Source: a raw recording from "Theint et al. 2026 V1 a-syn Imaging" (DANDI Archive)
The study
Thy1-jRGECO1a mice were injected in primary visual cortex (V1) with alpha-synuclein pre-formed fibrils, which seed aggregates like those in Lewy body dementias, or with a control solution. They were imaged awake through a cranial window over the following months, to ask how the pathology affects spontaneous and visually evoked activity.

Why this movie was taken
It is one of many recordings, not chosen for what it shows, and may be uneventful. Mouse 408, awake and head-fixed before a black screen, 5 months after injection; fibril or control is not stated. Two-photon imaging, upper layers of V1, 63 µm deep. The red calcium indicator jRGECO1a brightens when neurons and their processes fire; it does not report aggregates. Left: fluorescence, fixed contrast. Right: same field, dF/F above each pixel's 30th percentile, black 0%, white +60%; faint flickering grain is photon noise. Pixels 1.1 µm. The clip covers 0 to 59.6 s, 150 frames 0.4 s apart, each averaging 4 raw frames at 10 Hz, so fast events are blurred; excerpt of 3000 raw frames. Frames are rigidly aligned and smoothed; depth motion and bleaching are uncorrected. No stimulus events are given.

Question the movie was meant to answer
What spontaneous activity, if any, occurs in this field without a patterned visual stimulus, where and when?

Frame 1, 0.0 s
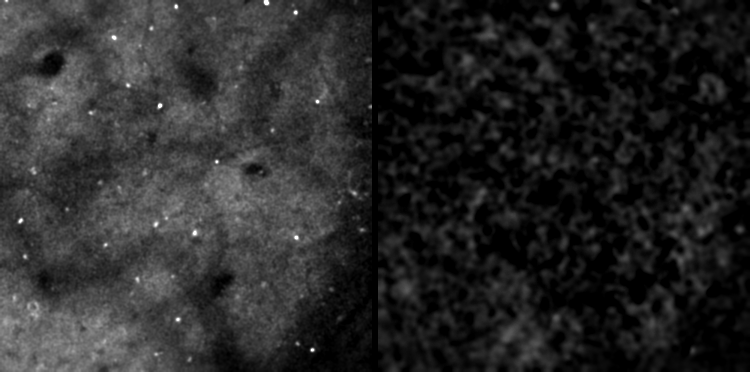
This field lies in the most superficial cortex, probably layer 1, where the main tissue is neuropil: a felt of fine dendrites and axons. In mouse V1, the apical tufts of deeper pyramidal cells meet long-range and local inputs here. The Thy1 promoter drives jRGECO1a mainly in pyramidal neurons, so the diffuse fluorescence probably comes largely from their processes, too fine to resolve singly. Dark gaps and bands are probably blood vessels, in or above the plane, or unlabelled cells. The compact bright spots stay dark in dF/F, so they are not firing now; they may be lysosomal indicator, which jRGECO1a is known to form, or autofluorescent lipofuscin, and cannot be read as alpha-synuclein aggregates.

When a neuron spikes or a dendrite is strongly depolarised, calcium enters and the indicator brightens, decaying over hundreds of milliseconds or longer. Without patterned input, awake V1 remains driven by recurrent, thalamic and arousal-related signals, and the recording asks what that drive produces here.

At this moment the network is near baseline. The dF/F is mostly weak grain, with slightly raised diffuse patches low in the field and a faint ring at upper right, possibly a cell body with a dim nucleus. Neither establishes an event from a single frame.

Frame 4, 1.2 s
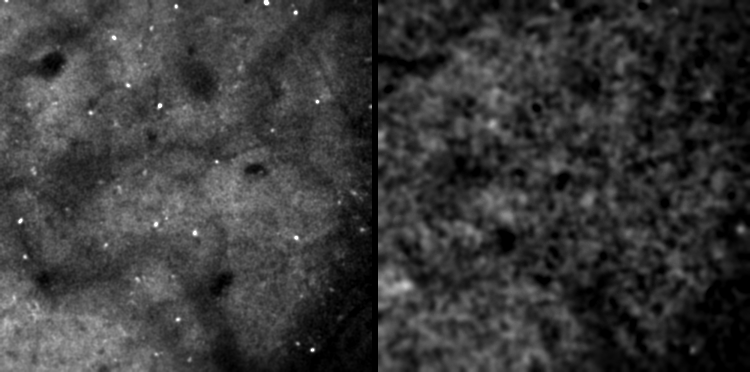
The superficial neuropil begins a shared calcium rise here. After staying near baseline at 0.4 s, dF/F increases across much of the field at 0.8 s and further by 1.2 s, to roughly 7 to 14% depending on the region. The rise is strongest through the central and left-hand neuropil, with a brighter patch near the left edge, while the right margin and the dark vessel-like bands lag. No single cell body or dendrite stands out, as expected if many fine axons and dendritic tufts are active together. In layer 2/3 of mouse V1, neuropil fluctuations are likewise coherent over at least 200 µm and reflect many processes at once (PMC5519560).

Such broad synchrony in awake V1 often follows changes in arousal or movement, which reach layer 1 through long-range and neuromodulatory axons; that source is a guess here. Fine structure keeps its usual match from frame to frame, so no depth shift is needed to explain the rise. The faint ring at upper right does not persist, so it gives no evidence of sustained somatic firing.

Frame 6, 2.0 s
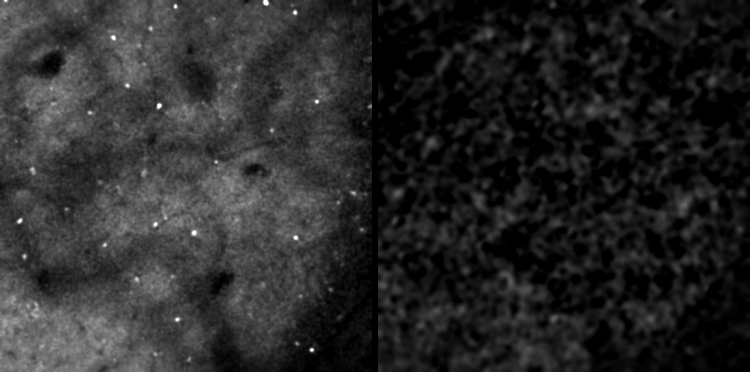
The shared calcium rise ends here: the superficial neuropil dims across the field by 1.6 s and is close to baseline by 2.0 s, with only faint residual signal, mostly in its lower part. The whole episode therefore lasted about a second. A brief burst of input to many processes would fit. In visual cortex jRGECO1a falls by half in about 0.1 to 0.4 s after activity stops (PMC6181368), so the firing itself need have been only slightly shorter than the fluorescence.

One small patch near the centre follows a different course. It is already raised at 1.2 s, peaks near 30% dF/F at 1.6 s while its surroundings fade to about a third of that, and is gone by 2.0 s. The fluorescence shows a short oblique streak there at 1.6 s, so a locally active dendritic branch or a cluster of axons is the likely source; no cell outline identifies it.

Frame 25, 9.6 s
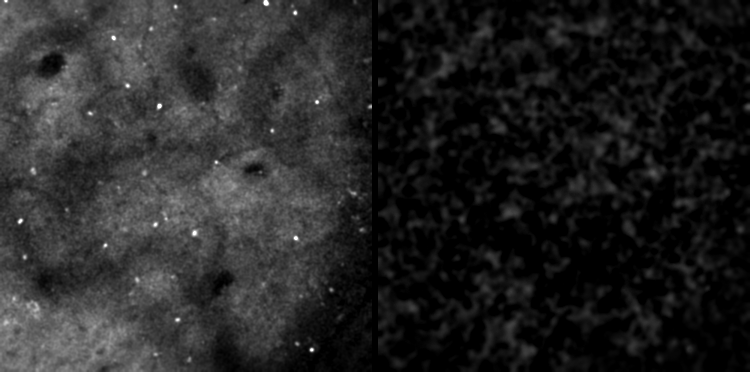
The superficial neuropil goes through a lull and then a run of brief shared calcium rises. dF/F dips at 2.4 s and again at 3.2 s, when the centre and left lie a few percent below their floor and the right side sits close to its own. It then rises at 4.4 s, most strongly at 5.6 s (about 8%), again at 6.8 s and weakly at 8.4 s, falling between, and is weak by 9.6 s. Repeated short bursts of common input to many dendrites and axons, perhaps tied to arousal, would fit this better than one slow swell. The dip is similar enough across the field, and fine structure steady enough, that tissue tilt is not needed.

A small patch left of centre stays raised over its surroundings throughout, including in the dip and between rises. Its excess does not flicker like the calcium rises but fades slowly, and dark tissue lies directly beside it, so a slow drift in focus or in an adjoining edge is likelier than a repeatedly active branch. No cell body fires identifiably.

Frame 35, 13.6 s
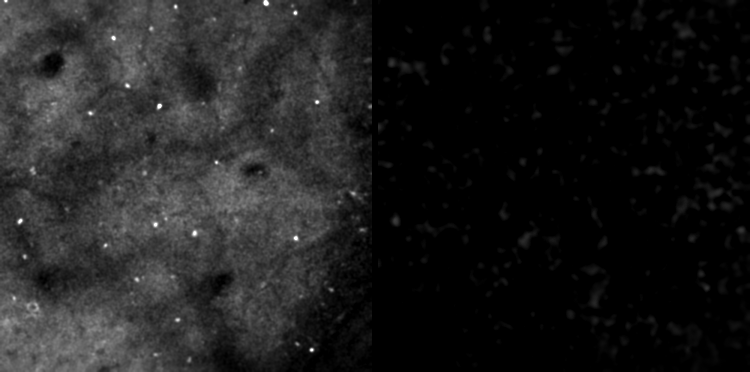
The superficial neuropil goes through another brief shared calcium rise and then sinks into its deepest lull so far. dF/F climbs by 10.4 s, most clearly in the upper and left-hand neuropil, is fading at 10.8 s, and is near baseline by 11.6 s. A short burst of common input would fit. Signal then falls at 12.4 s, partly recovers at 12.8 s, and by 13.6 s is 4 to 6% below its floor in the left, centre and right tissue alike.

A fall shared by the whole field fits low ongoing input to many processes, with all of them less active than usual; blood-volume changes could add to it. Fine structure stays as well matched as in neighbouring frames, so this lull gives no sign of tissue movement in depth.

The small patch left of centre keeps a weak excess over its surroundings, continuing its slow fade, which suits gradual drift rather than separate bouts of activity. No cell body fires identifiably.

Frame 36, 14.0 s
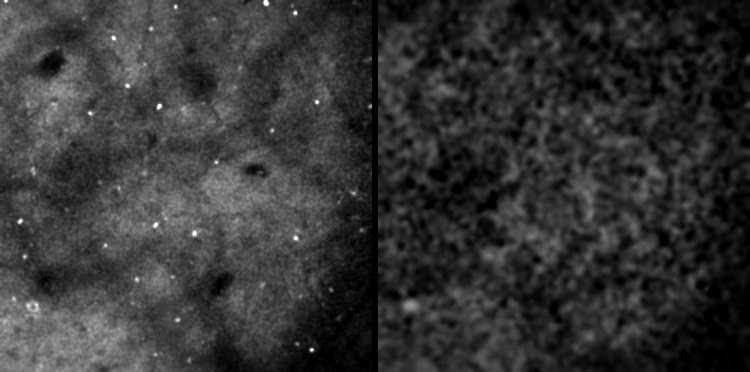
The superficial neuropil returns from the lull to a broad calcium signal within a single 0.4 s step, climbing from about 5% below its floor to 7 to 12% above it, strongest in the centre and low in the field. A fresh burst of shared input can do this, because calcium indicators rise quickly and many processes are recruited together. The whole field takes part, and fine structure is no less well matched than usual, so recovered focus is not the main cause. The dark lower right corner shows little in dF/F, but tissue there is dim and its signal is damped in the display, so it says little about local input.

The ring-like cell at lower left shows the most distinct local increase, about 25% against 10% in the neuropil around it. Its outline brightens in the fluorescence, and the excess is well beyond the usual noise, so it is probably a small somatic calcium event accompanying the common drive, although one frame alone supports it. The patch left of centre no longer stands out.

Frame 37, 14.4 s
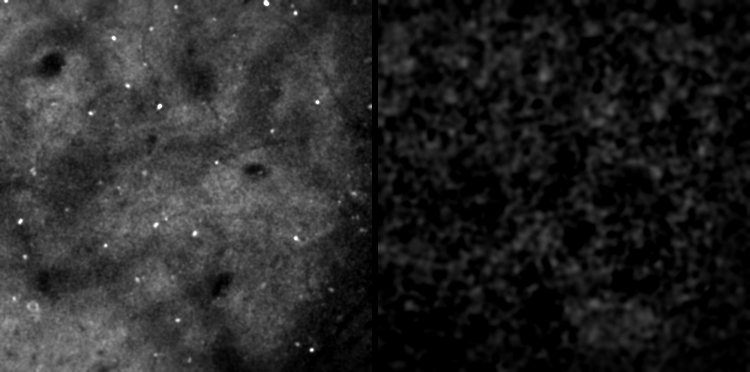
The superficial neuropil loses most of its shared signal within 0.4 s, falling from the burst at 14.0 s to 0 to 4% above baseline. In Thy1-jRGECO1a mice the indicator's fluorescence falls by half in roughly 110 to 180 ms after activity stops (PMC6181368), so a drop this fast needs no more than a short burst ending. Fine structure keeps its usual match from frame to frame, which gives a depth shift no support.

The ring-like cell at lower left also returns to baseline, so its event, if real, was as brief as the neuropil's and probably came from only a few spikes.

One diffuse patch of neuropil low in the field, right of centre and roughly 100 µm across, stays weakly raised while its surroundings darken. It exceeds them by only a few percent and did so before the burst as well, so it is a lasting small difference in baseline rather than newly sustained activity. No other cell body fires identifiably.

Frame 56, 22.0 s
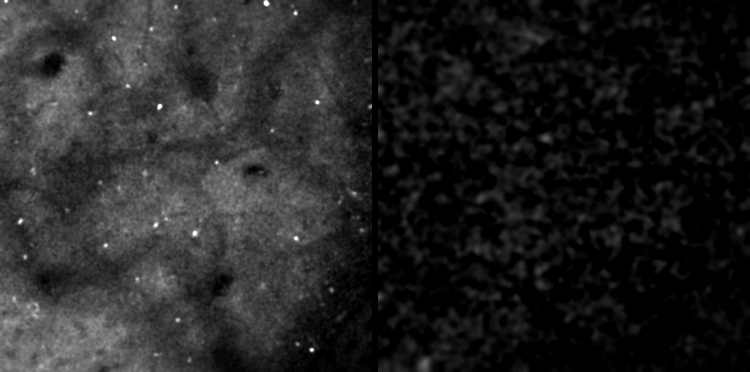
The ring-like cell at lower left fires here, and is the clearest somatic event so far. It brightens at 19.2 s, to about 28% dF/F, while the neuropil around it is still near baseline, stays modestly raised, and then reaches about 56% at 20.4 s before falling to 13% by 20.8 s and fading out over the next second. A ring with a dim centre fits cytoplasmic indicator around an excluded nucleus, so this is probably a neuron firing two bursts of spikes.

The superficial neuropil rises with the second burst but not the first. A broad, modest signal at 14.8 to 15.6 s, strongest in the upper left, fades by 16.4 s; after a dip at 18.0 s the field rises sharply at 19.6 s, falls at 20.0 s, rises again at 20.4 s and is quiet by 20.8 s. Brief common input to many processes would fit, with the cell partly joining it. At 20.4 s a faint, thin line about 75 µm long appears on the right, probably an active dendrite or axon.

The patch left of centre changes only slowly. By 22.0 s cell and neuropil are near baseline.

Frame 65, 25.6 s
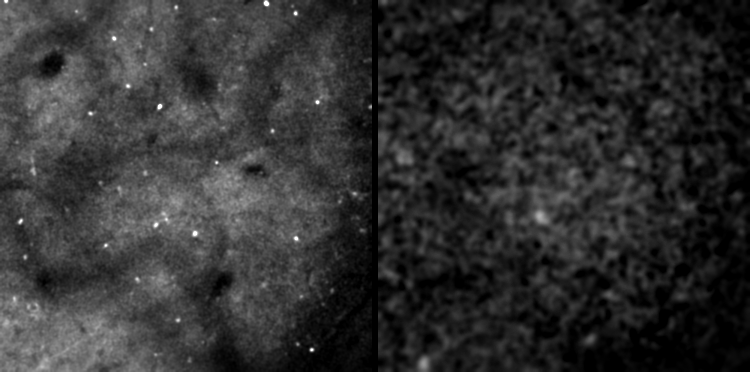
The superficial neuropil stays near baseline for almost three seconds, then enters another broad calcium rise. Apart from a brief dip at 22.8 s and a weak increase at 24.0 s, dF/F remains low through 24.8 s. By 25.2 s it is raised across most of the field and remains so at 25.6 s, strongest through the centre. Shared input to many fine dendrites and axons could drive this, and a rise within 0.4 s is fast enough for it. Fine structure keeps its usual match, so refocus is not needed.

The brightest focus, just left of and below centre, lies beside a small compact spot. At 25.2 s faint beads appear next to that spot, and by 25.6 s they join it in a short segment, while the larger static spots nearby look unchanged. A short stretch of dendrite or axon filling with calcium fits this better than a whole cluster coming into focus. It is separate from the slowly fading patch noted earlier, and no cell body fires identifiably.

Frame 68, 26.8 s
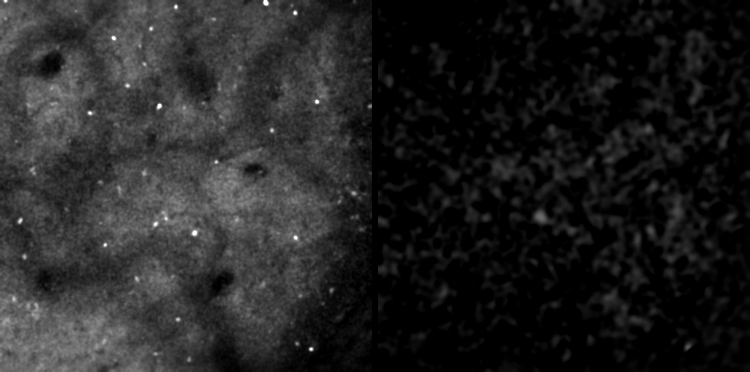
The superficial neuropil completes this shared calcium rise and settles again. dF/F peaks at 26.0 s, at about 17% in the centre and 10 to 12% elsewhere. Much of it is gone by 26.4 s, and by 26.8 s the field is within about 2% of baseline, slightly below it on the left and slightly above on the right. A brief burst of common input could produce the peak, and jRGECO1a clears quickly enough for this fall. A sub-micrometre sideways step occurs at 26.8 s, which can change how sharp fine processes look without any shift in depth.

The short segment left of and below centre behaves as an active process. It reaches about 35% dF/F at 26.0 s, as the neuropil peaks, then declines more slowly than its surroundings and is still distinct at 26.8 s. Longer calcium in one dendritic branch or axon than in the surrounding felt would fit, from later spikes or slower clearance. No cell body fires identifiably.

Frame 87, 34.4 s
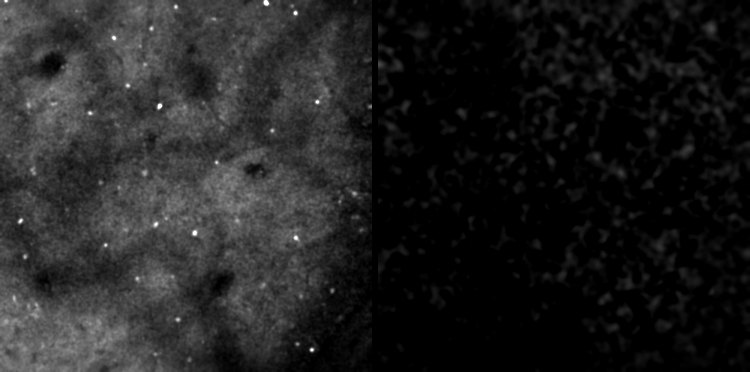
The superficial neuropil passes through one more broad calcium rise between lulls. Signal is low at 28.0 s, and at 29.2 s the central neuropil, just below the dark vessel-like gap right of centre, is raised in diffuse patches. By 29.6 s the whole field has joined, at 4 to 8%, and the rise is still broad at 30.4 s. It lingers longest in the centre, to about 31.2 s, and is gone by 32.0 s. A central start and a central tail would fit local dendritic or axonal activity that a wider shared input briefly joins. After a weak, partial return at 33.2 s, the left and lower tissue falls 2 to 5% below its floor by 34.4 s while the upper right stays close to its own baseline. Lower shared input on the left than the right is one reading; fine structure changes little, so tilt is not shown.

The short segment left of and below centre fades to baseline by 28.0 s and takes no special part in the later rise, as expected once the calcium in that process has cleared. No cell body fires identifiably.

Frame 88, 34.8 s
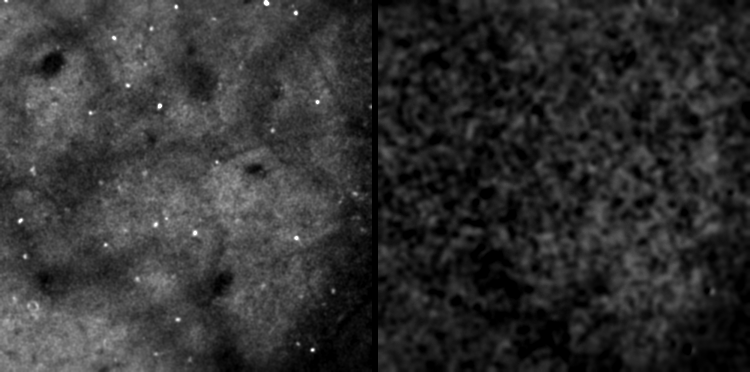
The superficial neuropil comes out of the lull within one 0.4 s step, with a broad calcium signal that is strongest toward the right (about 11%), moderate in the centre (8%) and weakest at lower left (4%). A short burst of shared input to many dendrites and axons could rise this fast. Unlike the burst at 14.0 s, which was at least as strong in the centre and low on the left as on the right, this one favours the right, so the drive does not recruit the field in the same proportions each time. Different sets of incoming axons being active on each occasion would explain that, although nothing here identifies them.

Movement in depth is not evident: the match of fine structure to the preceding frame is ordinary, and the ring-like cell at lower left shows no more than the variation expected from photon noise. One compact spot at lower right gives adjoining dark and bright dF/F points, which indicates a slight sideways displacement rather than firing. No cell body fires identifiably.

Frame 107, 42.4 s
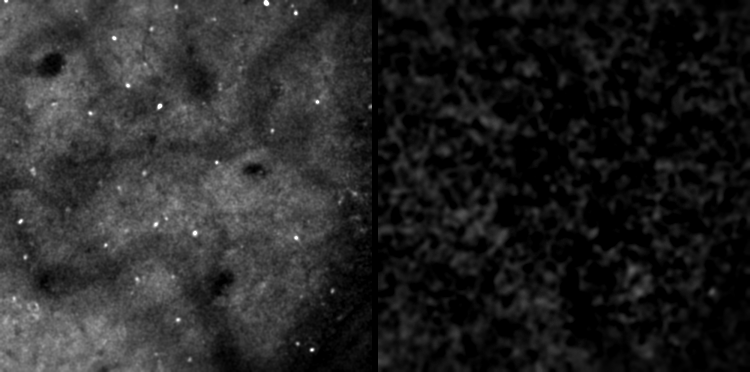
A single fine process fires near the centre while the superficial neuropil continues its shared rises. At 35.2 s and again at 36.4 s a thin, slightly curved line about 30 µm long brightens to the left of the dark gap right of centre, nearly vanishing between; the second event is stronger, about 40% above its surroundings. Two brief calcium transients along one stretch of dendrite or axon fit this well, and the static spots beside it do not move.

A small spot or ring on the lower edge of another dark gap, low and right of centre, brightens at 36.0 s. It could be a small cell or process beside a vessel, though movement of the edge is also possible.

The neuropil keeps its bias to the right at 36.0 s, rises across the field at 36.4 s, and returns to baseline by 37.2 s. It rises again from 38.8 s, peaking at 39.6 s and strongest at upper left, then more weakly at 41.6 s, and is low by 42.4 s. Repeated short bursts of common input, differently weighted across the field, would explain this.

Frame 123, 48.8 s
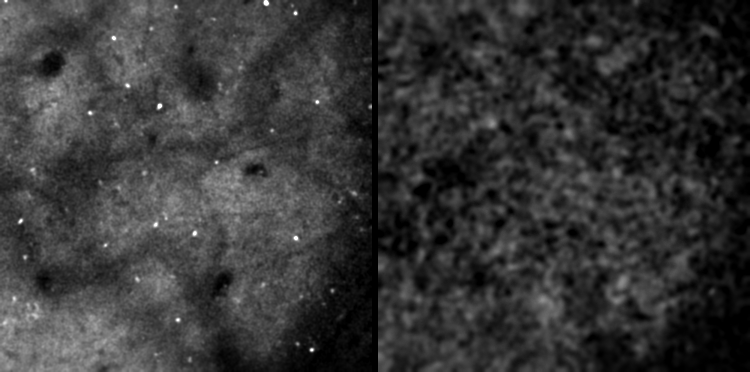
The superficial neuropil alternates quiet spells with two short calcium rises before a stronger one. dF/F is low from 43.6 to 44.8 s, deepest at 44.4 s, then rises at 45.2 s and, mainly in the left and lower tissue, at 46.0 s. After a further quiet spell from 46.8 to 48.0 s, signal climbs at 48.4 s and by 48.8 s is raised by 7 to 13% across the field, apart from the dim lower right corner and a dark vessel-like band at left. Brief common or arousal-related drive to many dendrites and axons could cause these. Fine structure stays ordinary through the last rise, so it does not depend on a depth shift.

At 45.2 s a small patch at lower left brightens to about 26%, several times the field's rise, and largely fades by 45.6 s; a local dendrite or axon cluster is probably active there.

Another patch, low and just left of centre, has crept above its surroundings over several seconds and stays raised between the rises. Such a slow change suits drift at least as well as activity. No cell body fires identifiably.

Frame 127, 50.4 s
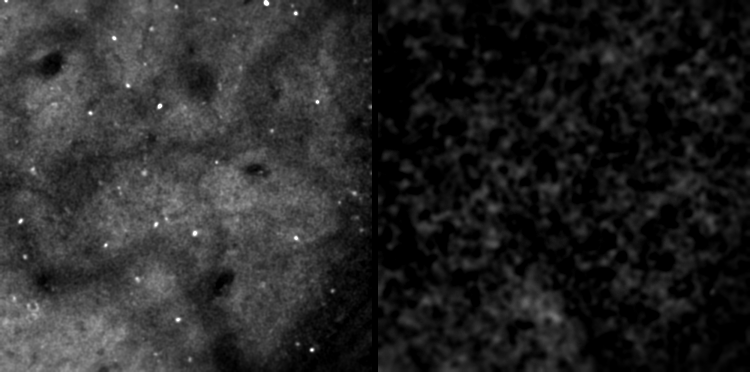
The superficial neuropil ends one shared calcium rise and produces another, very brief one. dF/F falls by 49.2 s, is lower at 49.6 s though still a few percent above baseline, rises evenly to 10 to 12% across the field at 50.0 s with the right side joining, and drops to 1 to 5% by 50.4 s. A short burst of common input to dendrites and axons could drive this, and the fall is within what jRGECO1a can do in Thy1 mice, where its fluorescence halves in under 0.2 s (PMC6181368). Neither the ring-like cell at lower left nor the rest of the fine structure changes beyond noise, so a depth shift is not needed.

The neuropil patch low and left of centre stays raised in all five frames, appears as a slanting streak at 50.0 s, and outlasts the wider signal. It adds a slowly growing offset to the shared rises instead of producing transients of its own. A persistently active dendritic or axonal bundle could do that, but slow drift in focus or in the adjoining dark vessel-like band is at least as likely. No cell body fires identifiably.

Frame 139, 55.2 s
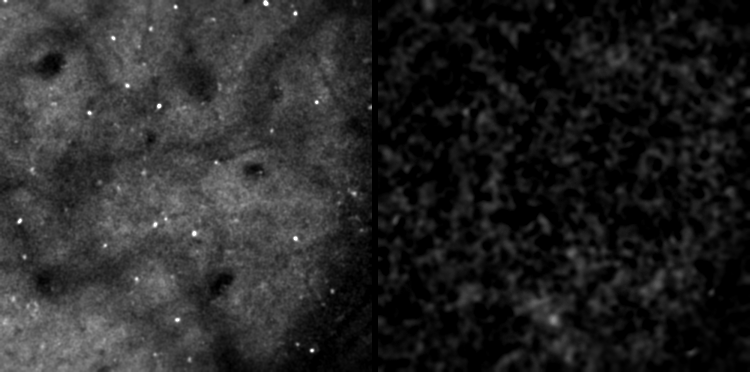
The superficial neuropil produces one more shared calcium rise and then a quiet spell. At 51.6 s dF/F reaches 7 to 10% in the left and lower tissue and about half that on the right. Weak signal lingers through 52.8 s and sinks to baseline at 53.6 and 54.4 s, with slight recovery by 55.2 s. Input that mainly recruits processes on the left, followed by low shared input, would fit. The lower right corner stays dark throughout because its tissue is dim, so it does not report a regional difference.

The patch low and left of centre remains raised throughout and at 54.4 s stands almost alone. At 55.2 s its sharpest point falls on a compact bright spot that has itself grown brighter, which a static body does if the focus drifts slowly. Slow drift therefore probably contributes to the patch, although the surrounding haze is wider than the spot.

At upper right, a small patch barely above the grain has also crept upward and looks ring-like at 55.2 s. It could be a cell body, but no cell outline in the fluorescence confirms it.

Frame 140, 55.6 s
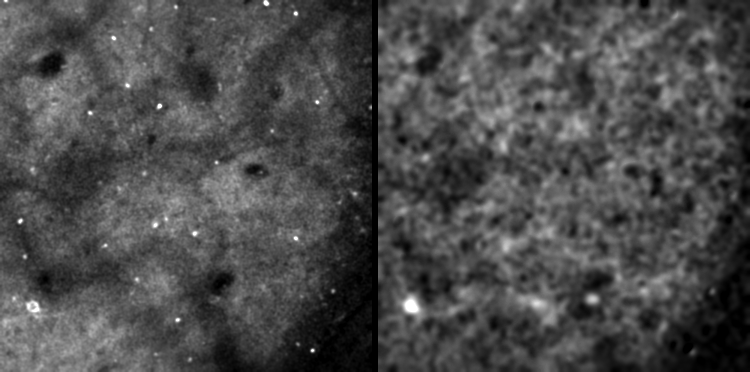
The superficial neuropil leaves its lull in the strongest shared calcium rise of the movie, 17 to 23% across the field within 0.4 s, and the ring-like cell at lower left brightens far more than the tissue around it. Its outline is about 15 µm wide with a dimmer centre, which fits a cell body whose nucleus excludes the indicator. It reaches about 57% dF/F, as it did at 20.4 s, and shines clearly in the fluorescence, so the neuron is probably firing again with the common drive. Fine structure elsewhere keeps its usual match, which argues against refocus.

Vessel-like gaps stay darker within the rise, so the signal comes mainly from the neuropil itself; the lower right corner is too dim to judge. The focus on the compact spot is no longer distinct.

A small bright focus appears below the dark gap low and right of centre, at about 57%, close to where a spot brightened at 36.0 s. It is probably a small active cell or process beside the vessel, though edge movement cannot be excluded from one frame.

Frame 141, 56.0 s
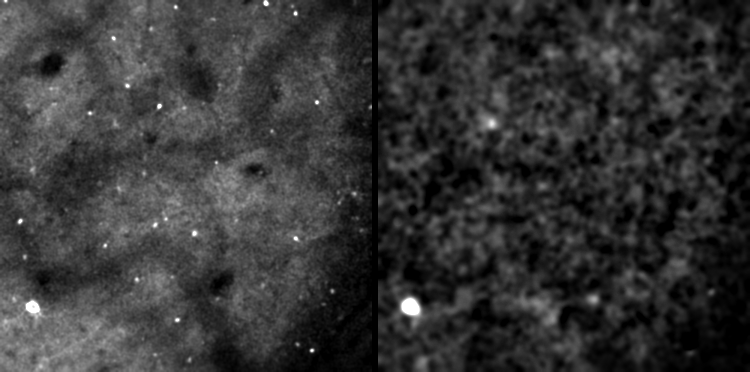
The cell at lower left keeps gaining calcium while the superficial neuropil around it loses about half of its signal. The cell reaches at least 79% dF/F, a solid patch at the top of the display range, and its outline saturates the fluorescence, whereas the neuropil falls to 8 to 11%, still as high as in many earlier rises. A neuron firing a burst would do this: calcium builds up over successive spikes in the soma, even as common input to the surrounding processes wanes. Most compact spots and dark gaps change little, so somatic firing is much likelier than refocus. Its type is uncertain; a soma this shallow is unusual for a pyramidal neuron.

The small focus below the dark gap low and right of centre persists at about 40%, fading from its peak, as a calcium transient would. At upper left a small focus stands out at about 37% and overlies no compact spot; it was already raised within the previous frame's wider signal, so a dendrite or axon cluster is probably active there. The patch low and left of centre persists weakly.

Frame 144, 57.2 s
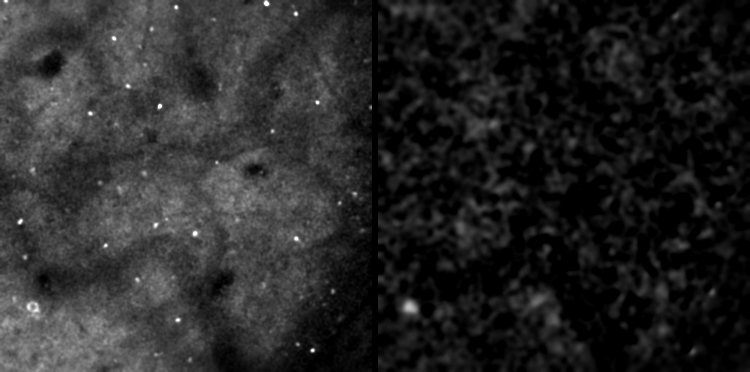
The cell at lower left lowers its calcium in steps while its body stays in view. Its dF/F is about 60% at 56.4 s, drops to 28% at 56.8 s and is 32% at 57.2 s, and the ring with a dim centre reappears in the fluorescence. Signal that falls and then holds, although the neuropil around it goes quiet, suggests a few further spikes after the main burst. The outline is retained, which further favours somatic firing over refocus. The display saturates at the peak, so its decay cannot be timed exactly.

The superficial neuropil keeps a shared signal of 7 to 12% through 56.8 s, then returns to 0 to 4% within 0.4 s. A drive held for more than a second and then ended would fit; it is the longest high plateau of the movie.

A sharp focus near the centre appears at 56.8 s, reaching about 46% with short arms, and is gone by 57.2 s, while the static spots on either side neither move nor blur. A brief event in a small dendritic or axonal branch fits better than movement, though a single frame cannot prove it. The upper-left focus fades gradually, while the patch low and left of centre persists weakly.

